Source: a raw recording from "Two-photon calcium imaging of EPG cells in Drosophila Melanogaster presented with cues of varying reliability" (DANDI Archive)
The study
Head-fixed Drosophila walk on an air-supported ball during two-photon imaging of EPG (head-direction) neurons, with a bright stripe and/or wind as direction cues. It asks how cue reliability shapes the head-direction signal and how cues are combined and learned.

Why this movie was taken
One of many recordings across flies and cue conditions. Adult female, fly 41, 60D05/GCaMP7f; wind is the only direction cue, in closed loop (it moves with the fly's turns), after a block pairing stripe and wind. GCaMP7f brightens with calcium, a proxy for activity. The protocerebral bridge runs across the frame; each half maps the full circle of directions. Top: fluorescence, mean of 12 planes. Bottom: rise above each pixel's 20th percentile, smoothed; leftover brain movement also shows. 183 frames, 0 to 59.49 s, about 0.33 s apart, 3 volumes averaged per frame; rotated 90 degrees, possibly mirrored; rigid in-plane motion correction; fixed contrast; scale not recorded. The clip has the most turning of three random stretches. Ball heading (cumulative degrees): 0 at 0 s, -83 at 10.5 s, 2 at 18 s, 159 at 25.5 s, 196 at 31.5 s, 197 at 39 s, 334 at 49.5 s, 298 at 54 s, 325 at 58.5 s.

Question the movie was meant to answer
How is EPG activity distributed along the bridge over time, and does it relate to the fly's turning when wind is the only direction cue?

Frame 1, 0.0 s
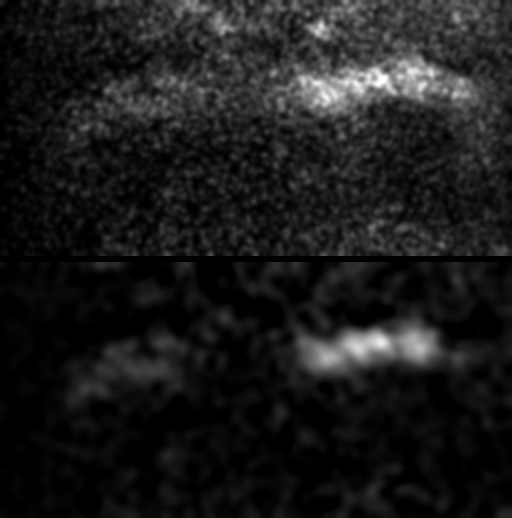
EPG neurons carry the fly's sense of heading. Their dendrites tile the ring-shaped ellipsoid body, and their axons run to the glomeruli of the protocerebral bridge, so each half of the bridge repeats the full circle of directions. From other work, recurrent excitation and broad inhibition, partly from Δ7 neurons in the bridge, confine activity to a "bump". PEN neurons push the bump round when the fly turns, and ring neurons anchor it to cues, with wind arriving by way of the antennae and, in the ellipsoid body, ER1 and ER3a ring neurons [PMC12724720]. Ring-neuron synapses onto EPGs are plastic, so the earlier stripe-wind pairing may have changed how wind maps onto the bump. With the stripe gone, this block tests whether wind plus self-motion can keep the bump tied to heading.

At this moment the EPG population is active, with calcium raised across about four neighbouring glomeruli in the medial and middle part of one half, strongest near the middle. The glomerulus beside the midline is quiet. Farther out, the next glomerulus laterally fluoresces but rises little above its own baseline, and the lateral tip, where the bridge bends away, is silent. The other half shows a fainter, broad rise, possibly the matching copy of the bump. Its dimness probably reflects uneven expression or imaging depth rather than a silent hemisphere, though one frame cannot settle this. It also cannot reveal which heading the bump represents.

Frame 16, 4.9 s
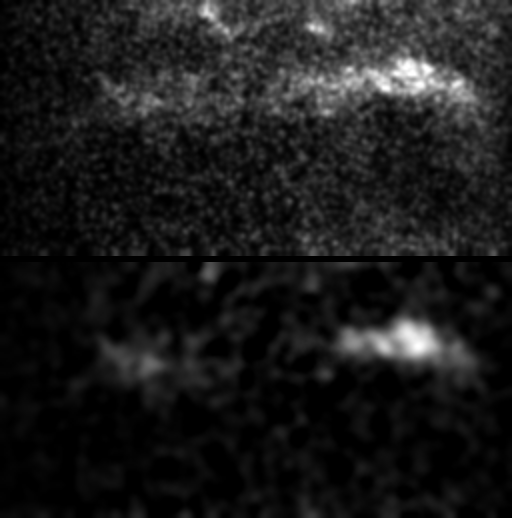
The EPG bump has moved along the bridge and narrowed. In the brighter half, calcium in the medial glomerulus of the bump fades slowly for about 2.5 s, then falls to roughly a third of its starting level, while the peak passes from mid-half to the next glomerulus laterally and the one beyond that begins to rise. The lateral tip itself stays quiet. The bridge stays in place, so activity is passing between neighbouring EPG neurons rather than the brain shifting.

The ball heading barely changes at first (-7 degrees at 3 s) and then reaches -33 at 4.5 s, and most of the bump's drift also comes after 3 s, so this looks like a heading update. Probably, PEN neurons on one side, driven more strongly by the turn, excite EPGs ahead of the bump while inhibition silences those behind. The wind moves with the turn, so it could contribute too.

The dimmer half loses its lateral activity and now peaks nearer the midline, a shift in the same direction across the bridge. That supports a matching copy, though its signal is weak and flickers.

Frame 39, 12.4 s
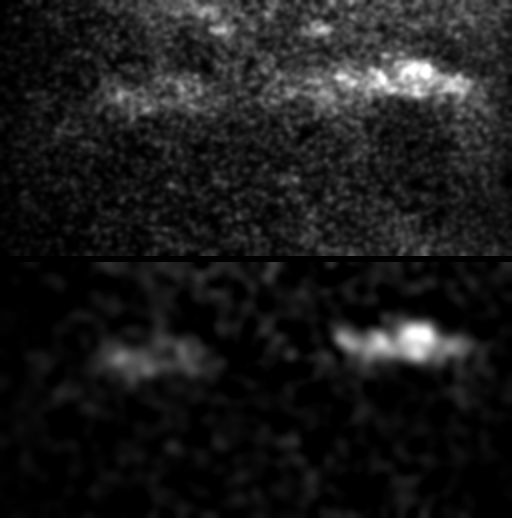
The EPG bump keeps drifting laterally, reaches its farthest point near 10.5 s, and has begun to come back. The peak in the brighter half stays on the same lateral-of-middle glomerulus throughout, but the balance of its flanks shifts. The glomerulus on its lateral side roughly doubles by 11.1 s while the medial shoulder falls to about half, and by 12.4 s both changes have partly reversed. In the dimmer half, the glomeruli nearer the midline become strongest at 10.5 s and then fade, so both copies make the same excursion and brief flicker is an unlikely cause.

The ball does likewise: -33 degrees at 4.5 s, -67 at 7.5, -56 at 9, -83 at 10.5 and -69 at 12. The bump even steps back slightly around 8 to 9.5 s, near the small reversal. The shift is about one glomerulus or less, as a turn of some 50 degrees predicts, so it shows as a change in weighting among active neurons rather than a new peak.

GCaMP7f calcium would fade much sooner without new spikes, so these neurons must keep firing. Recurrent excitation probably sustains them, PEN drive probably tips the balance between neighbours, and closed-loop wind could help.

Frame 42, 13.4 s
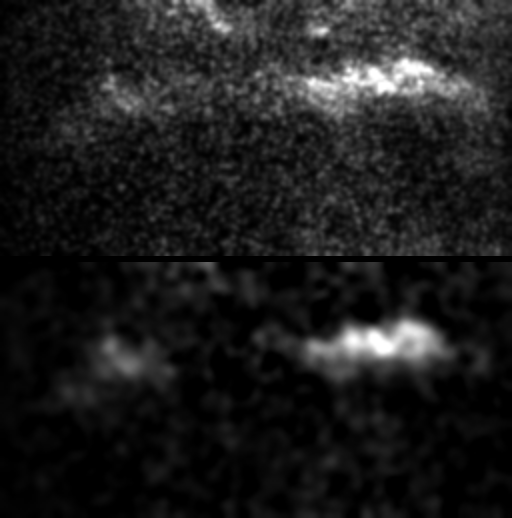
The EPG bump continues back toward the midline, reversing its earlier drift. In the brighter half, glomeruli medial to the old peak gain calcium step by step over about 1 s until they match it, and activity begins to reach glomeruli closer still to the midline. The glomerulus on the lateral flank fades. The old peak remains bright, so the bump has broadened; GCaMP7f's decay could leave some of this trailing signal even if firing there is already falling.

In the dimmer half, the rise disappears from the midline side and remains laterally. Both halves therefore shift the same way across the bridge, as expected for two copies of one heading signal, giving that half a clearer direction than before.

The reversal matches the ball, which goes from -69 degrees at 12 s to -43 at 13.5 s. Probably PEN neurons on the opposite side now drive the bump, though the closed-loop wind turns too and could also pull it.

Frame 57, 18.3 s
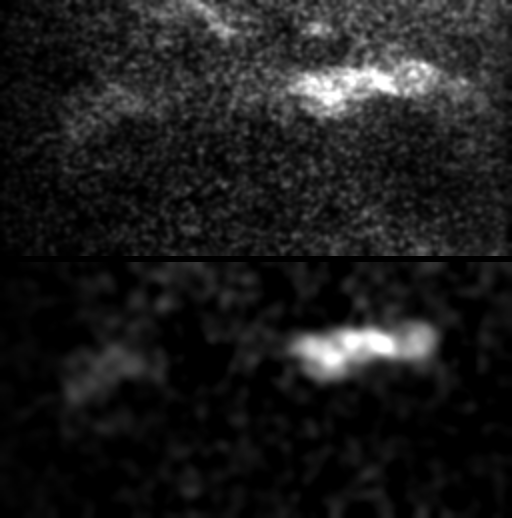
The EPG bump has completed its return toward the midline and lies close to where it was at 0 s. It arrives early: by about 15 s the medial glomeruli of the brighter half have gained calcium and the spread across the bump already matches the start, while the ball still reads -26 degrees, staying there until 16.5 s and reaching 2 at 18 s. The bump is therefore about half a glomerulus ahead for some 3 s, a small mismatch for so broad a bump. The former lateral peak then weakens unevenly, strengthening again at 17.7 s before fading by 18.3 s. The dimmer half spreads laterally while weakening, again consistent with a matching copy.

In other work, neighbouring glomeruli represent headings roughly 45 degrees apart, so the 85-degree turn back from -83 should move the bump about two glomeruli, as is seen. This out-and-back path suggests that the bump keeps a roughly stable offset to heading without the stripe. Self-motion integration through PEN neurons could achieve that alone, and wind could help correct drift; closed loop cannot separate them. The bump is wide here, but this fly's bump spans these glomeruli about as widely when it has the stripe, so the width need not mean weak cue drive.

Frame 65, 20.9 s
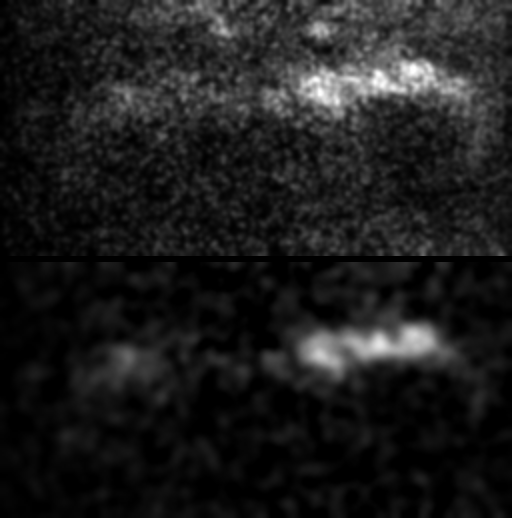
The EPG bump leans toward the midline and then relaxes. Until about 19.6 s the active glomeruli of the brighter half stay much the same. From 19.9 s the medial one gains calcium and leads by 20.3 s, the lateral flank fades, and the glomerulus beside the midline rises at 20.6 s. At 20.9 s this reverses in one frame: the medial peak drops by a third, the lateral flank recovers, and activity evens out along the bump. The dimmer half also gains a faint rise on its midline side at 20.9 s, so the slip back affects both copies. Sustained calcium throughout implies continued firing, probably maintained by recurrent excitation, with wind possibly adding a steady input.

The ball is still near zero at 19.5 s (-3 degrees) and reads 28 at 21 s, so the lean fits the start of a turn. The slip back does not, and one frame is too little to explain it.

The ball goes on to 159 degrees at 25.5 s. If the offset holds, most of that turn is still ahead, and the bump should continue past the midline end and reappear at the lateral tip.

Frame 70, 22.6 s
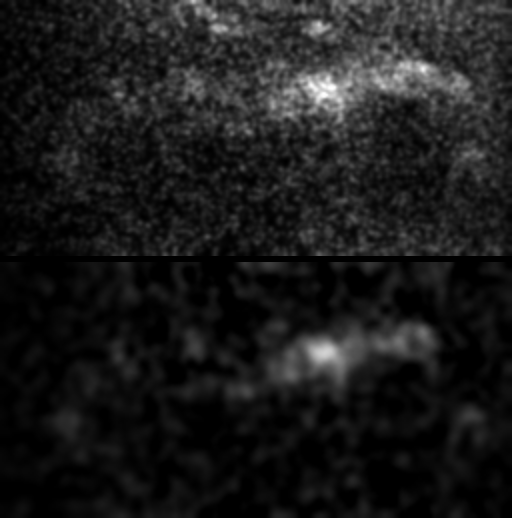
The EPG bump first slips back and spreads, then jumps toward the midline. At 21.2 and 21.6 s the middle glomeruli of the brighter half lead again and calcium reaches farther laterally than at any time since about 13 s. The dimmer half spreads toward the midline at the same moment, the same direction for both copies. By 21.9 s a medial glomerulus is strongest, yet a second hump persists more laterally with a dip between them, so the bump looks briefly split. Then the lateral hump halves by 22.6 s, activity extends closer to the midline, and the dimmer half's rise collapses. Faint rises appear at the lateral tips of both halves, possibly the start of the expected wrap-around.

The ball turns steadily the same way, 28 degrees at 21 s and 75 at 22.5 s, so the bump lags at first, by about one glomerulus, and catches up by 22.6 s. A sudden turn may briefly leave old and new positions both active, with PEN drive recruiting the leading neurons before inhibition silences the trailing ones. Frame averaging could also blend two positions, and a short reverse turn between heading readings cannot be excluded.

Total signal falls as the bump shifts, but the glomeruli near the midline are dimmer to begin with, so weaker expression there may explain it rather than a weaker bump.

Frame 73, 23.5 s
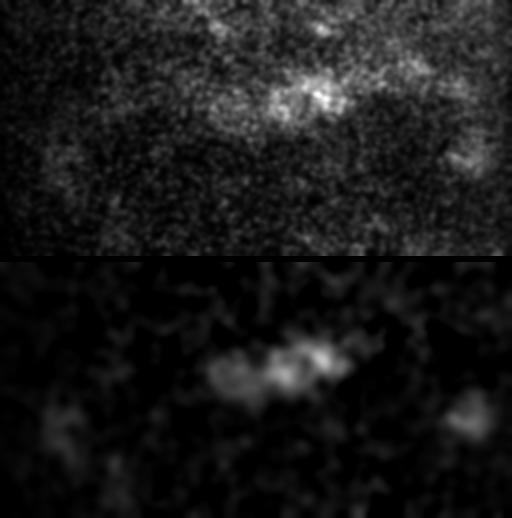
The EPG bump is now wrapping round the heading map. In the brighter half, mid-half calcium falls close to baseline by 23.2 s, while the leading medial glomerulus peaks around 22.9 to 23.2 s and the one beyond it rises almost to match it by 23.5 s. A weaker rise grows farther along, at or just across the midline, probably the other half's copy entering at its medial end.

Over the same frames the brighter half's lateral tip climbs steadily, and the dimmer half's tip stays faintly raised, so the tip signals at 22.6 s were a real start of the wrap-around. In other work, the bridge map repeats about every eight glomeruli, so activity near the midline should appear together with activity at both tips, as seen here. Probably inhibition silences the trailing glomeruli while PEN drive recruits those ahead. The direction still fits the turn toward 159 degrees, consistent with a maintained offset, though wind and self-motion remain inseparable.

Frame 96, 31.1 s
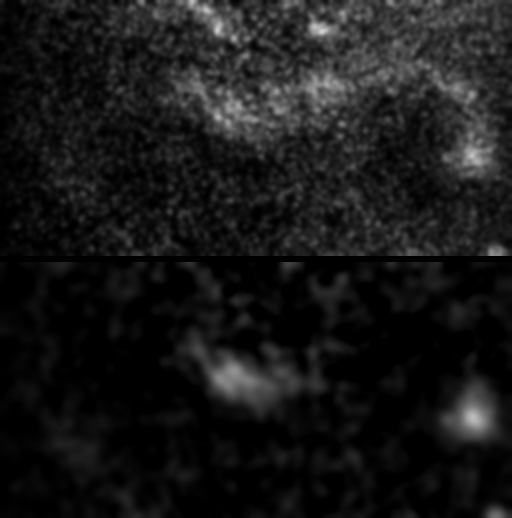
The EPG bump completes most of its wrap-around, holds, and then takes one more step. Activity now lies mainly in the brighter half's lateral tip and the dimmer half's medial glomeruli, as expected if these are matching copies of one heading signal.

Until about 25.5 s the leading medial glomerulus of the brighter half weakens as the tip and the dimmer half's medial glomeruli strengthen, while the ball reaches 159 degrees. The bump then straddles the midline for some 5 s, and so does the heading, at 159 to 167 degrees. At 29.4 to 30.1 s activity returns toward the trailing side while the lateral tip dims slightly, a wobble close to flicker. Between 30.4 and 31.1 s the bump steps on: the brighter half's glomerulus beside the midline loses nearly half its calcium, activity extends farther into the dimmer half, the tip is at its strongest, and the dimmer half's faint tip signal fades, as expected if that copy has left.

The step, rather over half a glomerulus, comes with the ball's turn from 164 degrees at 30 s to 196 at 31.5 s. Probably PEN drive returns for that short turn after recurrent excitation had held the bump still; wind's contribution remains inseparable.

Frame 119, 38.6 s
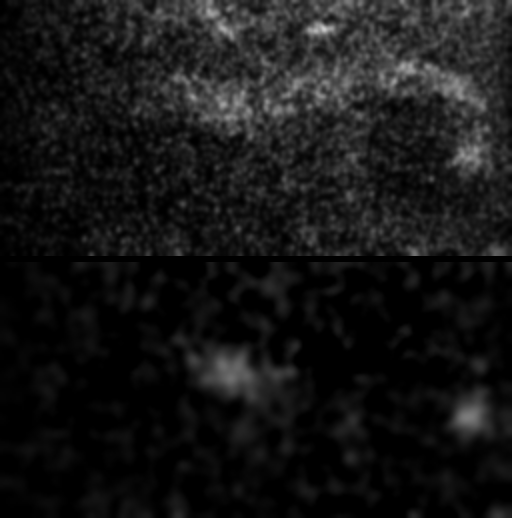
The EPG network keeps its bump in one place for about 7.5 s while its activity gradually weakens. Both copies, in the brighter half's lateral tip and the dimmer half's medial glomeruli, hold their positions to within about a third of a glomerulus. The tip declines from about 33 s onward, and the medial copy fades mainly after 36.0 s, so by 38.6 s both have lost roughly a third of their rise.

The ball heading stays at 195 to 197 degrees in every reading from 31.5 to 39 s, so the stationary bump again fits a stable offset. Recurrent excitation probably holds the position, with wind possibly helping to prevent drift.

The shared dimming suggests a drop in drive to the whole ring. In other work, bump amplitude rises with the fly's rotational speed [PMC9729112], and this fly was not turning; it may have stopped altogether, though walking speed is not given. Bleaching is unlikely, because the quiet middle glomeruli of the brighter half do not dim. Structures outside the bridge also lose about a tenth of their brightness, so a small focus change may add to the effect, and weaker cue drive remains possible.

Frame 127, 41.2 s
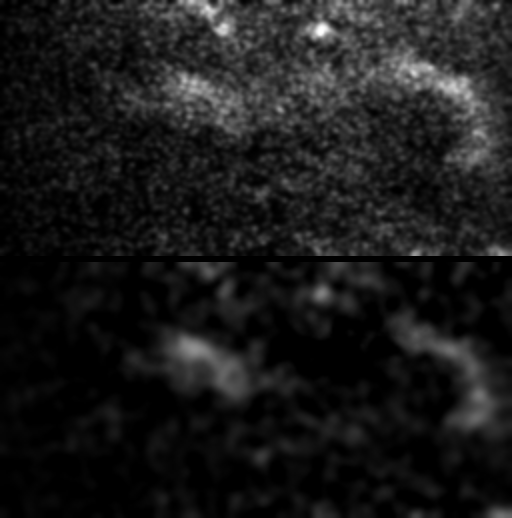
The EPG bump is moving again, in the same direction as before, and activity recovers as it starts. By 39.6 s both copies have brightened. In the dimmer half, calcium spreads laterally from the medial glomeruli, and the more lateral part becomes strongest by 40.9 s. In the brighter half, activity climbs from the lateral tip toward mid-half, weakly at 39.6 to 40.2 s and clearly by 41.2 s, as the tip dims.

The shift fits the start of a new turn, from 197 degrees at 39 s to 210 at 40.5 s. Recovery with movement strengthens the idea that the earlier dimming reflected a pause in walking, with PEN drive probably now returning. Structures outside the bridge also brighten, so brain movement may add to the rise, but not to its travel along both halves.

The bump is broad, partly from trailing calcium. With a stable offset, a heading near 277 degrees, equivalent to -83, should bring back the 10.5 s pattern.

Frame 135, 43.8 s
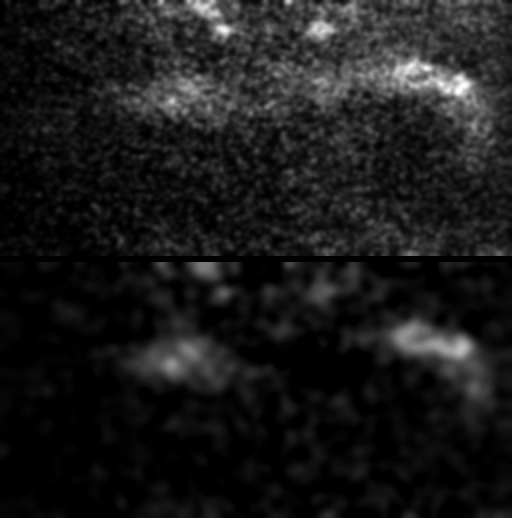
The EPG bump moves off the lateral tip toward the middle of the brighter half, but not smoothly. Calcium returns to the tip at 41.5 s and again at 42.8 to 43.1 s as the mid-half dims, with mid-half activity stronger in between. From 43.5 s the mid-half recovers, and by 43.8 s it holds two strong neighbouring peaks while the tip has lost more than half its calcium. The dimmer half slips back and recovers in step, ending with its rise farther lateral and its medial side weaker, so both copies show the same reversals and the same net shift.

Reversals lasting about a second are within GCaMP7f's reach, since its reported half-decay in flies is under 0.3 s [PMC10060165]. Because both copies slide along the bridge together and the bridge stays in place, small real swings of the heading signal are more likely than brain movement, although tissue outside the bridge changes brightness too. The fly may have paused or turned back briefly between readings, or the bump may simply be unsteady.

The ball reads 234 degrees at 42 s and 255 at 43.5 s. The bump now sits slightly lateral of its 10.5 s position, as expected just short of 277 degrees. This supports a roughly stable offset, probably through PEN-driven updating, with wind's share still unresolved.

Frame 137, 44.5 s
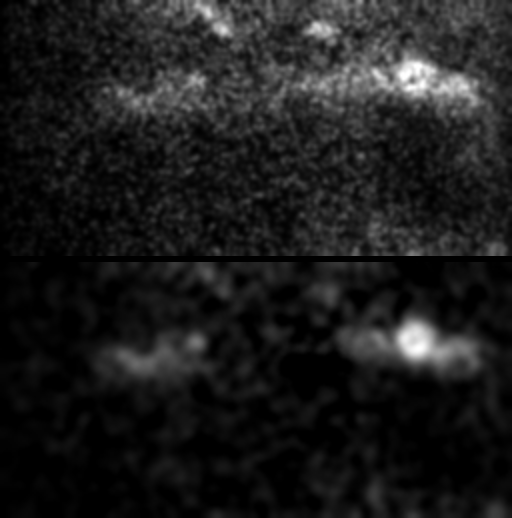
The EPG bump is still moving toward the midline and has sharpened around one glomerulus. In the brighter half, the more medial of the two matched peaks gains calcium by 44.1 s and clearly dominates by 44.5 s. The lateral peak weakens, the faint tail toward the tip fades, and the next glomerulus toward the midline begins to rise. The dimmer half's broad rise loses its medial edge and reaches farther laterally, a weak but matching shift.

The strong centre with weaker flanks is what recurrent excitation and surrounding inhibition should produce, while PEN drive probably favours the leading side. Brighter expression in this glomerulus than in its lateral neighbour may exaggerate the sharpening. Tissue outside the bridge does not brighten with the peak, so brain movement is a less likely cause, though the peak's height rests on one frame.

The fly is turning fast, from 255 degrees at 43.5 s to 295 at 45 s, which suits the quick handover. Heading at 44.5 s should be near 280, equivalent to -80, and the activity now closely repeats the pattern of 10.5 to 11 s, when the heading was about -80. The bump has therefore returned to the same place for the same direction.

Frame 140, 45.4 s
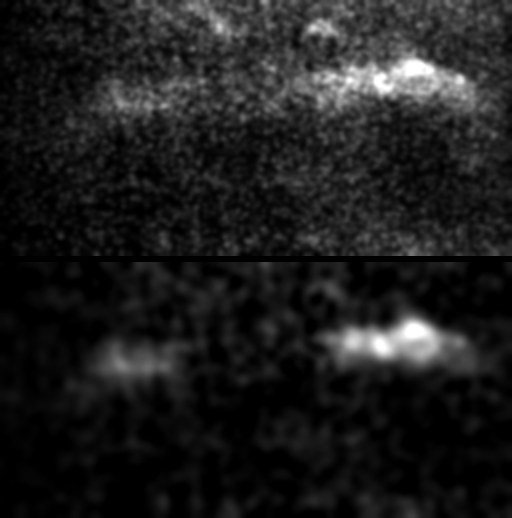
The EPG bump keeps advancing toward the midline by recruiting neurons on its leading side. In the brighter half, the mid-half glomerulus that dominated at 44.5 s stays strong, so that peak was not a one-frame fluctuation. The glomeruli medial to it gain calcium from 44.8 s, and by 45.4 s the nearest almost matches it while the lateral flank fades. The sharpening noted at 44.5 s was therefore brief, and the bump is broad again, partly perhaps because the indicator decays slowly in neurons being left behind.

The dimmer half loses its medial activity and keeps a weak rise laterally, again a matching shift.

This resembles the return after 13.4 s, as expected if PEN neurons are again driving the bump in the same direction, with wind possibly helping. If the offset holds, the bump should stop slightly short of its 18.3 s position, because 334 degrees at 49.5 s is equivalent to -26.

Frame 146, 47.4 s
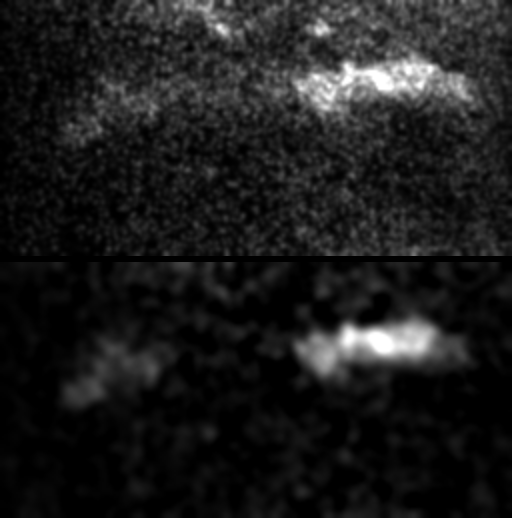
The EPG bump takes one quick step toward the midline and then nearly stops. In the brighter half, the glomeruli just medial to the old peak match it by 45.8 s, and the one beyond them rises from near baseline to about half their level within 0.5 s. From 46 to 47.4 s the distribution barely changes, with the old mid-half peak staying strong until 46.4 s and then slowly yielding to its medial neighbour. Two seconds is long for GCaMP7f decay alone, so the trailing neurons are probably still firing and the bump is truly broad, though frame averaging adds some blur.

The dimmer half weakens and extends toward its lateral tip, a faint but matching shift.

The step, about one glomerulus in a second, is larger than the turn from 295 degrees at 45 s to 314 at 46.5 s predicts, but the hold fits 318 at 48 s, when the fly has almost stopped turning and PEN drive should be weak. The pattern now resembles those between about 13.5 and 16 s, when the heading was -43 to -26; 317 degrees is equivalent to -43. The offset is therefore still roughly preserved after a full circuit, with the bump perhaps slightly ahead of the fly.

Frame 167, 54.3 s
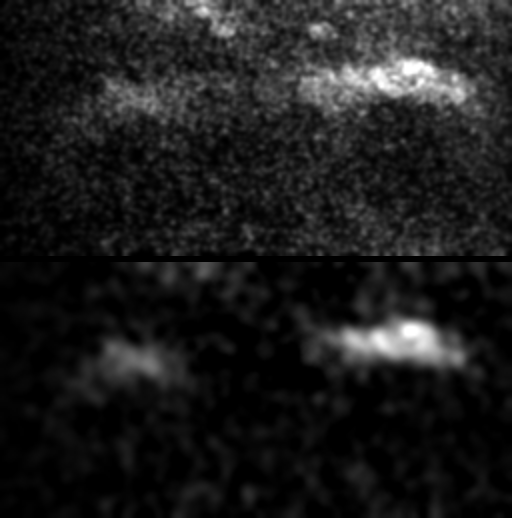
The EPG bump reaches its medial limit and then reverses, as the fly's turn does. In the brighter half, the medial glomeruli gain calcium until one is as strong as or stronger than the middle by 49.0 to 49.7 s, while the lateral flank fades. By 51.0 s that medial activity has dropped sharply. The peak then passes from mid-half to its lateral neighbour between 52.0 and 54.3 s, with a brief medial return near 53.6 s, and by 54.3 s the medial end is low and calcium spreads toward the lateral tip. The dimmer half's copy retreats from its lateral end toward the midline, the matching direction.

The ball peaks at 334 degrees at 49.5 s and falls to 314, 302 and 298 by 54 s, so the reversal follows the turn closely. Probably the opposite side's PEN neurons now drive the bump, with the wind's own reversal possibly helping.

The bump moves about one glomerulus for a 36-degree turn, close to the prediction. Its two ends differ, however. At 54.3 s it matches the pattern near 13 s, when the heading was similar, but at 49.7 s it matches 18 to 20 s, when the heading was near zero rather than -26. The bump therefore ran up to a glomerulus ahead at its medial limit, so the offset is preserved approximately rather than exactly.

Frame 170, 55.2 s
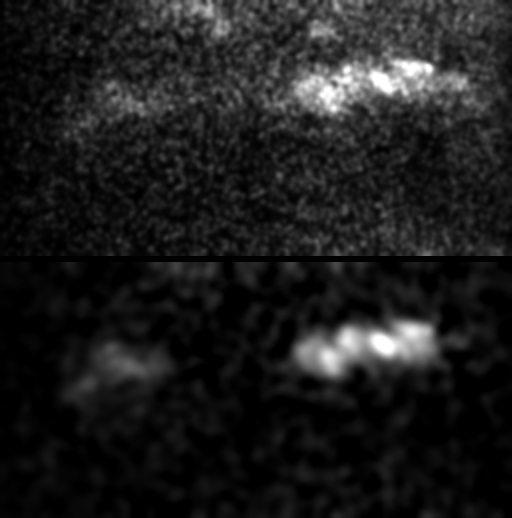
The EPG bump reverses again and moves back toward the midline, mainly by recruiting neurons on its medial side. In the brighter half, the glomeruli medial to the old peak brighten by 54.6 s, and the more medial one rises at 54.9 s and is strong by 55.2 s. Meanwhile the calcium that had spread toward the lateral tip fades, and the peak passes to the next glomerulus medially. The dimmer half's copy weakens slightly and extends toward its lateral tip, the matching direction, so a shift of the whole brain is an unlikely cause.

The ball goes from 298 degrees at 54 s to 332 at 55.5 s, so direction and timing both fit, with PEN drive probably having switched sides again and wind possibly helping. That turn predicts about three-quarters of a glomerulus, and the bump moves by roughly half to three-quarters of one within the second, so no overshoot is needed. Calcium now spans about four glomeruli, partly perhaps because trailing neurons have not yet dimmed.

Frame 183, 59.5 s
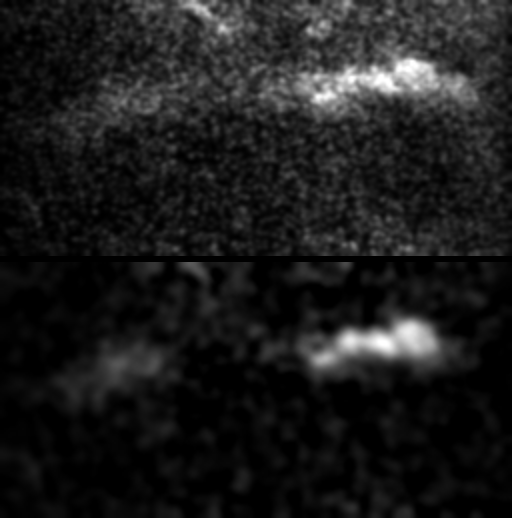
The EPG bump completes its move toward the midline and then swings back laterally. In the brighter half, calcium holds broadly across about four glomeruli until 56.9 s. The medial glomerulus is strongest from 57.2 to 58.5 s, as the lateral flank fades to about half. By 58.8 s the middle leads again, and by 59.5 s the lateral flank has recovered while the medial end dims. The dimmer half's weak rise touches its lateral tip at 57.5 s and then spreads back toward the midline, so both copies make the same swing.

The medial peak follows the ball's maximum of 337 degrees at 57 s and resembles the one at 49.7 s, near 334, so similar headings again bring similar activity. The swing back begins as the ball returns to 325 at 58.5 s, with PEN drive probably switching sides. The bump moves farther than this 12-degree turn predicts, though no heading is given after 58.5 s.

Across the minute, EPG activity follows turning through a full circuit without the stripe, about one glomerulus for each 45 degrees, and both halves agree. The bump is wide and its offset wanders by up to about a glomerulus; how much wind contributes beyond self-motion remains unresolved.

